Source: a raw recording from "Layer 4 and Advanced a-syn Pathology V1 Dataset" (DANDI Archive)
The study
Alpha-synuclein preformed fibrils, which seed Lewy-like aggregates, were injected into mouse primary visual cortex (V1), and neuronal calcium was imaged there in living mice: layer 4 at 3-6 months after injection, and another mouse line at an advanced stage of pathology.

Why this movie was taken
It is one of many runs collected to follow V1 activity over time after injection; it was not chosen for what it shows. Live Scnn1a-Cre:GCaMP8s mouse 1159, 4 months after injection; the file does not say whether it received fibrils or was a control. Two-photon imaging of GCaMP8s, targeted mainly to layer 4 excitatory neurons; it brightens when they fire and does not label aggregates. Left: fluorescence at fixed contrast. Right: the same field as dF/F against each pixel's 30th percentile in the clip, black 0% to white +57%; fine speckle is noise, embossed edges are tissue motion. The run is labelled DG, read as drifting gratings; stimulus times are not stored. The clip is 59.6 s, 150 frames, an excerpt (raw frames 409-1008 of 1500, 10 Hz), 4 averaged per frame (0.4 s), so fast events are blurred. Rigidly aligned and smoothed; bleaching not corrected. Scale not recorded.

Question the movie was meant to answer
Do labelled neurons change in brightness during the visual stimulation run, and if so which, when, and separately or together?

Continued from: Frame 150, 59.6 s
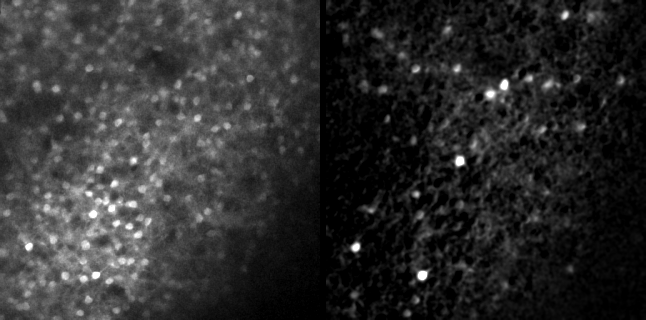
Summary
Layer 4 excitatory neurons receive thalamic visual input. When they spike, calcium enters and brightens GCaMP8s, then clears, so each transient reports recent firing. Over this minute, activity passed among single neurons and small overlapping groups. An upper-right neuron fired at 7.6 s, overlapping an upper-left one that peaked at 8.4 s, and a right-edge neuron at 17.6–18.0 s. Upper-left cells rose together at 27.2 s. A right-hand group was partly active at 33.2–33.6 s and 35.2 s, then rose together at 38.4 s. Two distant neurons, lower left and upper left, were high from 45.6 to about 48 s. An upper-left group followed at 49.6–50.0 s. A central neuron was high from 51.6 s and still active at the end, with a dip at 56.4–57.2 s. Broader but still sparse recruitment came at 58.4–59.6 s. Signals held for seconds probably reflect repeated or sustained spiking. Field-wide rises of up to 16% and losses of up to 17% changed cells and haze together. Embossed edges show that movement often accompanied them, as at 43.2 and 49.6 s, but sideways movement alone cannot change the field's mean brightness. Depth changes, shared neuropil calcium or altered light through the tissue remain possible. Several of the losses, as at 16.4 s, left cell outlines unchanged and give no clear sign of a focal shift.

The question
Partly answered. Labelled neurons clearly change brightness, mostly separately or in small groups. The right-edge neuron is still the strongest cell at 18.4 s after the haze has gone. The lower-left neuron exceeds the ceiling at 43.2 s and stays well above its surroundings at 43.6 s after the general rise collapses. Upper-left somata rise together at 49.6 s and are still up at 50.4–50.8 s, when the field is below baseline. At 59.6 s the right-of-centre pair, the central neuron and two lower-left somata are high together. No population-wide firing is convincing, although a shared neuropil response cannot be excluded from the field-wide rises. Without stimulus times, no change can be tied to gratings. A run of the same mouse labelled spontaneous, two months later, also shows sparse activity, transients lasting several seconds and similar field-wide swings, so none of these features marks visual drive. Fibril effects cannot be judged.

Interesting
Neighbouring cells sometimes rise together but fade differently, notably the right-hand group, whose four members rise within one 0.4 s step at 38.4 s, and the upper-left group (49.6–52.4 s). They may share input while differing in tuning or excitability. Confidence is moderate for co-recruitment and low for cause. Motion-corrected, neuropil-subtracted correlations across repeated gratings and grey screens would test this.

The central neuron stays high for about four seconds from 51.6 s, far beyond usual GCaMP8s decay. Sustained spiking is likely; slow calcium clearance is possible. Confidence is high that the elevation is real, since it outlasts several field-wide swings, and low on mechanism. Cell-attached recording during imaging, compared between fibril and control mice, would separate them.

Many of the brightest lower-left somata change little. They may carry more indicator, have high resting calcium or fire steadily, and high baseline alone would shrink dF/F. Confidence is low, since depth and uneven illumination also matter. Depth stacks, a calcium-independent reference label and lifetime-based calcium measurement would help, with later aggregate staining to test any link to pathology.

